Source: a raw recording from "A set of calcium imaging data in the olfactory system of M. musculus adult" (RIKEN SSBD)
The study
In vivo two-photon GCaMP imaging of the adult mouse olfactory system, from sensory neurons in the nose to mitral/tufted cells in the olfactory bulb. The collection compares activity during nasal airflow (natural breathing, artificial sniffing or continuous flow) and during odors at several dilutions.

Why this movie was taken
It is one trial of a series pairing guaiacol 1:1000 or acetophenone 1:100 with periodic or continuous airflow; here guaiacol with continuous airflow (both inferred from file labels). The odor itself may be pulsed. The signal is from mitral/tufted cells, inferred to be their dendrites in glomeruli; GCaMP (variant not recorded) brightens when calcium rises. Both panels show the same 509 x 24 µm strip, 0.66 µm per pixel. Top: fluorescence, lightly smoothed. Bottom: dF/F against the 47-52 s mean, 4 µm blur: black no change, red, yellow, white increasing rises, blue, cyan falls. 207 frames, 0.106 s apart, each the mean of 3 scans, cover 47.0-68.8 s of a 76 s recording. Odor onset was not recorded; about 54 s is inferred from other trials. No motion or bleaching correction; not chosen for its content, so it may be uneventful.

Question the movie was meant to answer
Does calcium signal in this strip change around odor delivery under continuous airflow, and if so where, when and in which direction?

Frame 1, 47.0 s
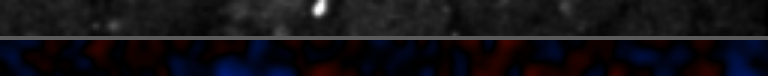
The strip crosses the input layer of the olfactory bulb, where mitral and tufted cells send dendritic tufts into glomeruli. Each glomerulus collects axons from sensory neurons that express one odorant receptor. Their glutamate depolarizes the tufts, calcium enters and GCaMP brightens, while periglomerular and other interneurons can suppress the same cells. Mouse glomeruli are usually 50-100 µm wide (median effective diameter 78 µm, PMC12686850), so a 509 µm strip could sample several, though only as thin slices.

Sniffing normally delivers odor in bursts, and sensory neurons can also respond to airflow itself. Continuous flow takes away that rhythm, so this trial tests whether guaiacol alone raises calcium in some glomeruli, lowers it in others through inhibition, or produces a response that fades as receptors adapt.

At 47.0 s, before the inferred onset, the tissue appears to be at rest. Resting GCaMP is dim and diffuse, as expected of fine dendritic neuropil, but two slightly brighter blocks flank one compact, very bright body and end in faint borders, so they may be separate glomeruli. The body, about 10 µm across, is probably a cell body or an indicator-filled cell; its brightness alone does not mean it is active. The dF/F shows only weak, scattered rises and falls that fill no glomerulus-sized unit, so noise and small spontaneous fluctuations cannot be separated here.

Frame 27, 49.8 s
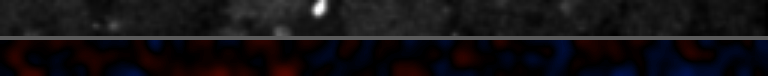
One patch of neuropil about 45 µm wide, beside the bright body, is probably a glomerulus whose tufts fluctuate together before the inferred odor onset. Its calcium signal lies below the baseline mean at 47.4 s, rises above it at 48.4 s, with the tufts themselves visibly brighter, and is back near baseline by 48.8 s. Tufts at one end of the strip rise at 47.4 s while this patch is low, so the two vary separately. The small bright spots hold their positions, which argues against sideways tissue movement, though not against a brief shift in depth.

In other work, sister mitral and tufted cells are synchronized by shared sensory input, gap junctions and glutamate spillover; a brief burst here would fit that. The low point need not be inhibition, because the baseline average itself includes such rises. The earlier note saw no glomerulus-sized units; this patch now suggests one. By 49.8 s nothing is sustained, so a later odor response must outlast or exceed these fluctuations.

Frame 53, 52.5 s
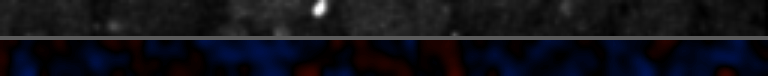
The same probable glomerulus beside the bright body keeps fluctuating as a unit, still before the inferred odor onset, but more weakly than at 48.3 s. Its tufts rise together at 50.8 s and again at 51.6 s, each by about 7-8% and roughly half the size of the earlier burst. They sink to about 9% below the mean at 52.0 s and remain slightly low at 52.5 s. Equally wide patches of neighbouring neuropil vary by only 1-2%, and the bright body holds its brightness, so these are probably real calcium changes rather than noise or a depth shift. Repetition within the same borders supports shared sensory drive or local coupling, and the irregular spacing gives no sign of breathing or another rhythm.

On the other side of the bright body, the slightly brighter block about 70 µm wide, possibly a second glomerulus, shows no comparable unified rise. A rise of a few percent at the far end at 51.1 s is within that tissue's usual flicker. Nothing is sustained by 52.5 s, so this is still background activity.

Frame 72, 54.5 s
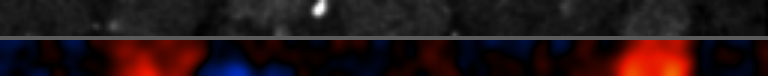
Two separate glomeruli now switch on together, probably the first guaiacol response. Tufts in a ~45 µm glomerulus toward the far end, slightly below baseline at 54.2 s, rise strongly by 54.5 s and brighten enough to show a rounded border. A weaker rise fills a ~60 µm patch about 330 µm away, on the other side of the bright body. The timing fits the inferred odor onset, and the silence of the ~70 µm block between them argues against tissue movement. Most likely, sensory axons carrying guaiacol-sensitive receptors release glutamate onto both sets of tufts, though one time point cannot yet exclude a spontaneous burst.

The glomerulus beside the bright body does not join in. It had just fired its largest spontaneous burst so far, up about 23% at 53.8 s, and the far glomerulus rose weakly with it, by about 9%. The bright body and the ~70 µm block did not change, so this was probably shared background drive rather than a depth shift. By 54.2 s its tufts were low again, and at 54.5 s its edge next to the weaker responder is clearly below baseline. Interneurons driven by active glomeruli could suppress it, but its dip began before the visible responses, so this may be its ongoing fluctuation.

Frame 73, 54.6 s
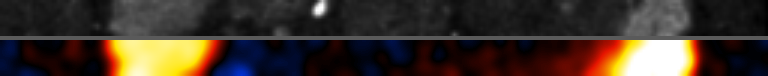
The two responding glomeruli climb steeply together, so a spontaneous burst in one of them now looks unlikely and a shared guaiacol input more likely. In about 0.1 s, tufts in the ~60 µm patch go from a weak rise to a strong one, and the ~45 µm glomerulus toward the far end rises further, to the top of the dF/F scale. Both now stand out as bright, sharply bordered units in the fluorescence itself. Such a fast, nearly uniform rise fits many sensory axons releasing glutamate together, probably amplified by coupling among sister tufts. The far glomerulus was ahead at 54.5 s, but this may reflect stronger drive rather than an earlier start.

A weak rise also extends tens of micrometres from the far glomerulus toward the bright body, perhaps from out-of-focus tufts or nearby dendrites. The ~70 µm block stays near baseline, and the glomerulus beside the bright body remains slightly low at its edge, without deepening clearly, so new inhibition is not established.

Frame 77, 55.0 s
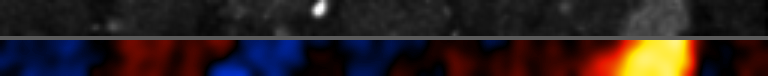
The two responding glomeruli now part ways. Tufts in the ~60 µm glomerulus hold their high calcium until 54.7 s, then lose nearly all of it by 55.0 s. The far glomerulus stays at the top of the dF/F scale through 54.8 s and only then starts to fall, remaining strongly active. A drop this fast, even through GCaMP's own decay, means calcium entry into the first tufts has largely stopped. Sensory drive may have ended, perhaps with an odor pulse, or interneurons may have cut it short. The far tufts probably get stronger or longer input, though more accumulated calcium would also prolong their signal.

The glomerulus beside the bright body now sinks more broadly below baseline, and from 54.7 s the ~70 µm block dips across its width, easing by 55.0 s. Because the block was previously quiet, lateral inhibition by interneurons becomes more plausible, but the dips are small and may be lost background drive.

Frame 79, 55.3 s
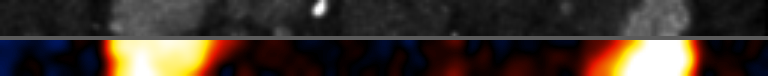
Both responding glomeruli fire a second burst, so the earlier collapse was a pause in the response, not its end. Tufts in the ~60 µm glomerulus begin to rise by 55.1 s and are near the top of the dF/F scale across their whole width by 55.3 s. The far glomerulus is still falling at 55.1 s, then rebounds to the top of the scale. Their steep rises coincide within the frame interval, so neither clearly leads.

Bursts about 0.65 s apart, shared by glomeruli ~330 µm apart, point to a common rhythmic drive. Pulsed odor, residual breathing or bulb circuits could supply it. Breathing-linked airflow alone is unlikely: in trials of this series with artificial sniffs every 0.6 s, the same ~60 µm glomerulus follows each sniff even before odor, whereas here it showed no such rhythm before 54.5 s. Rapid recovery argues against lasting adaptation or depletion of transmitter.

The glomerulus beside the bright body and the ~70 µm block return near baseline during this burst. That weakens the case for immediate lateral inhibition, though delayed inhibition remains possible.

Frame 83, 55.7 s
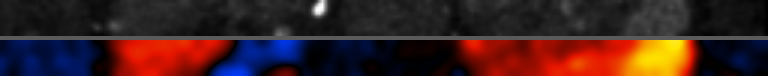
A third territory joins the response late. Neuropil about 110 µm wide, between the ~70 µm block and the far glomerulus, stays near baseline through 55.5 s, rises weakly at 55.6 s and more clearly by 55.7 s. It climbs while the far glomerulus falls and stops sharply at the block, so it is not simply light spilling from that glomerulus. These tufts may belong to one or two glomeruli with weaker, slower guaiacol input, or be released from inhibition; a depth shift is less likely but possible.

The ~60 µm glomerulus peaks at 55.4 s and falls quickly. The far one holds until 55.5 s and is still strongly active at 55.7 s, so its longer response repeats.

The glomerulus beside the bright body and the ~70 µm block dip from 55.4 s, as in the first burst; the block recovers by 55.7 s, the glomerulus stays low. This repeated lag strengthens the case for delayed interneuron inhibition, though rhythmic loss of background drive would look similar.

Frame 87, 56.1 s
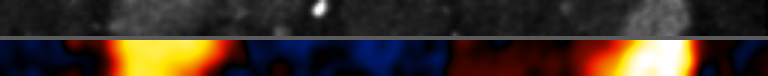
Both guaiacol-responsive glomeruli fire a third burst, about 0.6 s after the second, so a repeating, shared drive is now well supported. Tufts in the ~60 µm glomerulus are clearly rising by 55.8 s, reach the top of the dF/F scale at 55.9 s and are already falling at 56.1 s. The far glomerulus jumps at 55.9 s and still holds most of its calcium at 56.1 s, repeating its longer response. The apparent lag could again be masked by its decaying calcium. Neither weakens much across these bursts, so strong adaptation is not evident. The pace of about 1.6 per second matches the 0.6 s artificial sniff used in other trials of this series. As airflow is continuous here and no such rhythm preceded the response, odor pulsed at that interval is now more likely than breathing.

The ~110 µm territory loses about half of its rise by 55.8 s and keeps fading while the two responders climb. Its response was therefore brief and out of phase: probably delayed weak input or a short release from inhibition, rather than the slow sustained input I suggested.

The glomerulus beside the bright body stays low through this burst, easing slightly. The ~70 µm block dips weakly from 56.0 s, about 0.2 s after the ~60 µm glomerulus begins its steep rise, as in the first two bursts. That constant delay supports burst-driven inhibition of the block more than of the glomerulus beside the bright body, though rhythmic loss of drive is not excluded.

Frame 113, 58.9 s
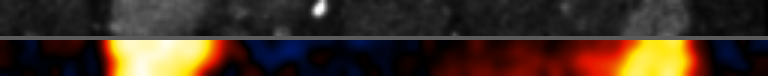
The guaiacol response continues as a regular train: five more bursts peak in both responding glomeruli near 56.5, 57.1, 57.7, 58.3 and 58.9 s, about 0.6 s apart. Each time, tufts in the ~60 µm glomerulus reach the upper part of the dF/F scale and then lose most of their calcium. Far tufts rise to the top of the scale and empty only partly before the next burst. The interval scarcely varies, which fits an externally clocked odor pulse better than breathing or a drifting bulb rhythm. Full recovery at each burst argues against strong adaptation or transmitter depletion so far.

The far rise now trails that of the ~60 µm glomerulus by about 0.04-0.08 s, whereas the first two bursts began together. The lag recurs burst after burst, so it is probably real even though shorter than one averaged frame, perhaps through receptor kinetics or local inhibition.

The ~110 µm territory is more active at 57.5 s, when both responders are low, supporting its out-of-phase response. The ~70 µm block dips weakly with nearly every burst and recovers, again about 0.2 s after the rise. The glomerulus beside the bright body instead stays low throughout, about 8% below baseline on average, with no clear beat: probably sustained inhibition, or lost background drive.

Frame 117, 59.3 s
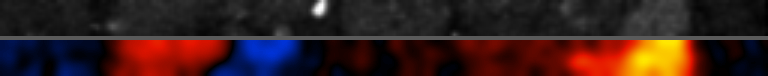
The current guaiacol burst runs its course in both responding glomeruli, and the far one lags. Tufts in the ~60 µm glomerulus are near their peak at 58.9-59.0 s and lose most of their calcium by 59.3 s. Far tufts are still climbing at 58.9 s, reach the top of the dF/F scale at 59.0-59.1 s and remain strongly active at 59.3 s. Different receptor kinetics, odor arrival or longer sensory drive could each hold the far glomerulus back.

The glomerulus beside the bright body sinks to about 13% below baseline at 59.3 s as its ~60 µm neighbour falls. Dips nearly this deep occurred before the odor, and over the bursts so far its fluctuations do not keep step with the responders. A burst-locked part of its suppression is therefore not established; the sustained deficit is the firmer finding. The ~70 µm block dips weakly at 59.1 s and recovers by 59.3 s, keeping its usual delay.

The ~110 µm territory stays weakly raised, but falls from about 11% to 6% while both responders are at their peak and returns to 12% as they come down. Stray light would do the opposite, so this supports its out-of-phase response.

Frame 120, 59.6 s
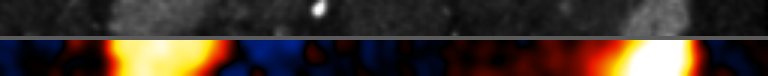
Both guaiacol-responsive glomeruli fire again, about 0.6 s after the previous peak, so the shared drive keeps the rhythm it had near onset. The dF/F scale hides it in the far glomerulus, but in the fluorescence itself both peaks are now roughly a tenth lower than in the strongest early bursts. This suggests modest adaptation, in sensory neurons or at their synapses, although slight bleaching could add to it.

The far glomerulus again lags. Tufts in the ~60 µm glomerulus climb strongly by 59.4 s, peak at 59.5 s and ease slightly by 59.6 s, whereas far tufts are still losing calcium at 59.4 s, jump by 59.5 s and peak at 59.6 s. The far signal had already fallen well below its peak, so decaying calcium is less able to mask an earlier start. A lag of about 0.05-0.1 s is probably real, perhaps from receptor kinetics or odor arrival in the nose.

The glomerulus beside the bright body stays about 7-11% low, a sustained deficit that shows no clear response to this burst. The ~70 µm block dips only weakly.

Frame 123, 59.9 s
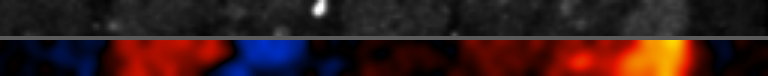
Both guaiacol-responsive glomeruli come down from their burst in the usual order. Tufts in the ~60 µm glomerulus are already falling at 59.7 s and keep only a weak rise by 59.9 s. The far tufts stay near the top of the dF/F scale through 59.7 s, then drop but remain clearly active.

As they fall, the ~110 µm territory rises from 59.8 s, most strongly in a small focus about 30 µm outside the far glomerulus. A local rise while its bright neighbour dims is not stray light. It again supports a delayed response, probably from late, weak sensory input; the focus could be one juxtaglomerular cell or a dendrite.

The glomerulus beside the bright body eases at 59.7 s, then sinks clearly by 59.9 s. Its ~60 µm neighbour is still above baseline, so stray light would lift this signal and cannot create the deficit. The dip is no deeper than its usual fluctuations around the sustained deficit, so it need not be triggered by this burst; sustained interneuron inhibition and loss of background drive both remain possible. The ~70 µm block dips faintly and recovers.

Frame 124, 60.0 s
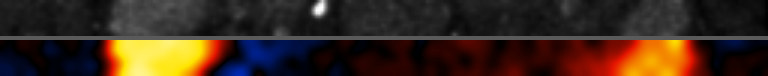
The next guaiacol burst ignites the ~60 µm glomerulus while the far one has barely begun to respond. In about 0.1 s its tufts go from a weak rise to a strong one, about three quarters of a full burst, across almost their whole width, and the glomerulus stands out again in the fluorescence. So sharp a rise suggests a synchronized volley of sensory glutamate, probably amplified by coupling among the tufts. It keeps the 0.6 s schedule.

The far tufts show no upturn, although they are well below their peak, but their steep fall has stopped. New input is probably just starting to balance the decay. This supports a real lag, but one shorter than the 0.1 s between frames.

The ~110 µm territory fades and its small focus no longer stands out, so that late activity was brief. The glomerulus beside the bright body eases but stays low, though stray light from its rising neighbour may account for part of this.

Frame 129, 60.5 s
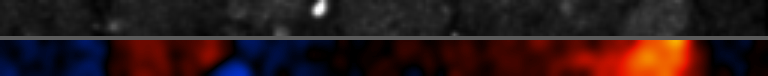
The guaiacol burst completes in the familiar sequence, with the far glomerulus joining slightly less than 0.1 s late. Tufts in the ~60 µm glomerulus peak at 60.1 s, 0.6 s after their last peak, and lose nearly all their calcium by 60.5 s. Far tufts show their upturn only at 60.1 s, stay at the top of the dF/F scale through 60.2 s, then fall steeply but remain clearly active. Their prolonged activity may largely reflect a later start and a larger peak, rather than longer sensory drive. Peak fluorescence in both is about 10-15% below the strongest early bursts, so adaptation is at most modest.

The glomerulus beside the bright body eases to near baseline by 60.3 s, then sinks again by 60.5 s, most at its edge next to the ~60 µm glomerulus. Fading stray light may deepen this fall, and its timing has varied from burst to burst, so it is weak evidence for burst-triggered inhibition. The ~70 µm block dips weakly at 60.1-60.3 s and recovers, keeping the delay of about 0.2 s it has shown throughout; this small, regular dip is the better candidate for delayed lateral inhibition.

The ~110 µm territory stays weakly raised, with only a slight late rise this time.

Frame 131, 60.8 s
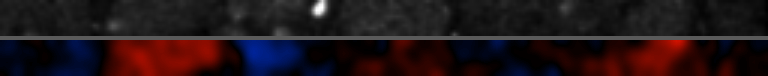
The rhythmic guaiacol drive seems to falter here: the next full burst is late. By the recent spacing of about 0.6 s, tufts in the ~60 µm glomerulus should have peaked near 60.7 s, but they regain calcium only gradually, reaching a modest rise by 60.8 s rather than climbing most of the dF/F scale within 0.1-0.2 s. The earlier bursts kept nearly constant intervals, so a missing odor pulse is the simplest reading; weaker or less synchronized sensory input could also explain it.

Without a new volley, the far tufts keep falling to a weak rise, and their border fades in the fluorescence. Their activity between earlier bursts was therefore probably mostly unfinished calcium decay, with little sustained drive. The ~110 µm territory fades to near baseline.

The glomerulus beside the bright body sinks across nearly its whole width while its ~60 µm neighbour rises, so fading stray light cannot explain this deepening. Sustained inhibition or lost background drive still can. The ~70 µm block, which dipped during the bursts, now rises weakly, by about 4%, as if released from inhibition.

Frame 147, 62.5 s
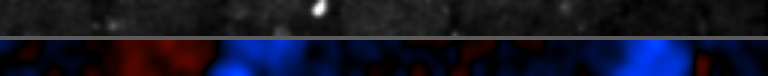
The burst-by-burst guaiacol response has stopped, about 6 s after it began, and the two responders part ways. The far glomerulus crosses baseline by 61.1 s and keeps sinking, until its tufts are about a fifth below their pre-odor signal at 62.5 s and dimmer in the fluorescence itself. Decay of burst calcium alone cannot produce this undershoot, and general bleaching would not spare the ~70 µm block. Post-odor inhibition, afterhyperpolarization or loss of background sensory drive could explain it.

Tufts in the ~60 µm glomerulus instead continue their slow climb to about 21% at 61.0 s, then fade gradually to 8% by 62.5 s. This slow wave, far weaker than a burst, repeats after the last burst in a second guaiacol trial. Lingering odor, unsynchronized sensory input or rebound from inhibition may sustain it. Odor offset is likely, because the bursts end at nearly the same time in other trials of this series.

The ~110 µm territory rises weakly at 61.1 s, then fades. The glomerulus beside the bright body is deeply low at 61.0 s, nears baseline at 61.3 s and sinks again by 62.5 s without a preceding burst, so its troughs need not be burst-triggered inhibition. The ~70 µm block peaks weakly at 61.0 s and settles.

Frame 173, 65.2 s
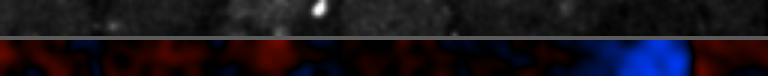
The two suppressed glomeruli now separate. The far responder stays deeply below its pre-odor calcium throughout, more than 4 s after crossing baseline, reaching about 20% below and regaining only a little. So lasting a deficit after its strong guaiacol bursts makes a brief inhibitory volley unlikely. Sensory neurons left quiet by adaptation, prolonged inhibition or a long afterhyperpolarization could explain it. Tissue drift is not the cause: fixed structures move by only a fraction of a micrometre, too little to produce it, and the same glomerulus shows the same deficit after guaiacol in other trials. A narrow strip along its outer border stays weakly raised, perhaps neighbouring processes whose calcium decays slowly.

The glomerulus beside the bright body instead recovers in steps: it nears baseline at 63.4 s, dips again at 63.8 s, and rises weakly above baseline by 65.2 s. Its ~60 µm neighbour's slow wave fades to a weak, patchy rise over this period, so stray light cannot drive the recovery. Its background fluctuations are probably returning as suppression lifts or sensory drive resumes.

Beyond the ~60 µm glomerulus, neuropil at that end of the strip rises slowly by about 5%. No guaiacol-like burst appears, and the ~70 µm block remains near baseline, supporting odor offset.

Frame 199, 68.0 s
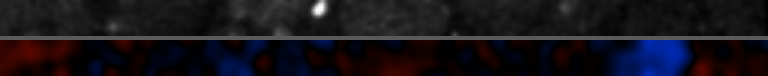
The system settles back toward its pre-odor state, except in the far glomerulus, whose tufts remain well below their earlier calcium about 7 s after crossing baseline. Their deficit is nevertheless easing, from about 18% at 65.2 s to 12-14% at 68.0 s. Recovery over many seconds fits adapted or quieter sensory input, or prolonged inhibition, better than brief afterhyperpolarization. In other work, habituation after a longer, 30 s odor was traced to adapted sensory neurons, not failing transmission in the bulb (PMC4585128), so a peripheral cause is plausible. The raised strip at its outer border also persists.

Tufts in the ~60 µm glomerulus lose their weak, patchy rise and sit near baseline by 68.0 s, with no comparable undershoot. Strong guaiacol bursts alone therefore do not dictate a lasting deficit; the two glomeruli probably differ in receptor adaptation, background drive or local inhibition.

The glomerulus beside the bright body dips at 65.6 s and more at 66.0 s, rises at 66.3-66.6 s and dips again by 67.0 s. This supports returning background fluctuations, rather than sustained suppression or a steady rebound. The ~70 µm block rises briefly by about 7% at 65.3 s and otherwise flickers weakly, and no guaiacol-like burst recurs.

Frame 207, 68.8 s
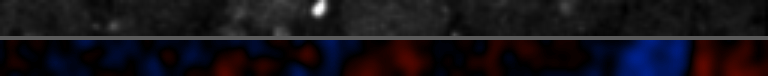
Spontaneous background activity continues, while the far glomerulus keeps its deficit to the end, nearly 8 s after crossing baseline. Its tufts recover little between 68.0 and 68.8 s, staying about 10-15% low. Persistently quieter sensory input or prolonged inhibition remains likely.

The glomerulus beside the bright body dips across its width at 68.3-68.4 s, then returns through baseline to a weak, partial rise by 68.7 s. Part of the ~110 µm territory dips weakly at the same time, so a brief loss of shared drive is possible. No burst precedes this dip, which again shows that its earlier troughs were not all burst-triggered inhibition. The ~60 µm glomerulus and the ~70 µm block only flicker near baseline.

Calcium therefore did change around the inferred odor period: two glomeruli fired ten bursts 0.6 s apart despite continuous airflow, the ~110 µm territory rose weakly and out of phase, and a neighbouring glomerulus was held low. Odor pulsed at that interval most likely set the rhythm, because none of this tissue showed it before or after the bursts; without a valve or breathing record, this stays an inference.

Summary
Olfactory sensory neurons release glutamate onto mitral/tufted cell dendrites in glomeruli. Calcium entry brightens GCaMP, while local interneurons can suppress the same cells. Before the inferred odor onset, activity was weak, though the probable glomerulus beside the bright body rose briefly, most strongly at 48.3 and 53.8 s. At 54.5 s two glomeruli about 330 µm apart switched on together, probably through guaiacol-sensitive receptors. Both fired ten bursts about 0.61 s apart, the last near 60.2 s, with peak fluorescence falling by only about 10-15%. The ~60 µm glomerulus emptied quickly. The far ~45 µm glomerulus stayed active longer and, after the first bursts, rose up to 0.09 s later. The glomerulus beside the bright body averaged about 7% below baseline, without keeping step with the bursts. The ~70 µm block dipped a few percent about 0.2 s into most bursts, and a ~110 µm territory rose weakly between them. After the last burst the ~60 µm glomerulus made a slow wave to 21% at 61.0 s and reached baseline by 68.0 s, whereas the far one fell below baseline from 61.1 s, to about 20% down, and stayed low to 68.8 s.

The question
Mostly answered. Calcium changed clearly, in place-specific directions, close to the inferred odor period. Two glomeruli rose strongly and rhythmically from 54.5 to about 60.5 s: the far one is still bright at 55.0 s while the other has paused, and both are raised at 59.3 and 60.5 s. The glomerulus between the ~60 µm responder and the bright body fell, most clearly at 55.0 and 59.3 s. At 68.8 s only the far glomerulus shows a clear, broad deficit. Movement is not the cause: fixed structures shifted by only a fraction of a micrometre. A second guaiacol trial under continuous airflow repeats the bursts, the surround deficit and the late deficit. With acetophenone, the block and the glomerulus beside the bright body burst instead, so the pattern depends on the odor. Attribution to guaiacol remains inferred, because odor onset was not recorded and no odor-free trial was compared.

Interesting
1. Bursting persisted under continuous airflow at the 0.6 s interval of the artificial sniffs in other trials. Residual breathing is a poor explanation: with periodic airflow the same ~60 µm glomerulus follows each sniff before odor by about 25%, but here that rhythm was under 1%. Pulsed odor most likely paced both glomeruli; breathing that carries odor too weakly to drive airflow responses is not excluded. Record respiration and odor valve timing, then repeat with steady odor and with clean air.

2. The far glomerulus rose together with the other in the first two bursts, then lagged by about 0.03-0.09 s, and similarly in the second guaiacol trial. Receptor kinetics, growing adaptation, odor arrival or indicator saturation could explain this. Confidence is moderate, because the lag is shorter than one averaged frame. Analyse the unaveraged scans, vary concentration and image the sensory axons simultaneously.

3. Deficits took three forms. The ~70 µm block dipped with a fixed delay, which suggests burst-driven lateral inhibition. The glomerulus beside the bright body stayed low through the odor, suggesting sustained inhibition or lost background drive. The far glomerulus stayed low afterwards, and in acetophenone trials it also sinks after a single transient, so repeated bursts are not required; adapted input or prolonged inhibition are likely. The deficits are fairly certain, their causes are not. Repeat trials with sensory-axon imaging and local GABA receptor block.

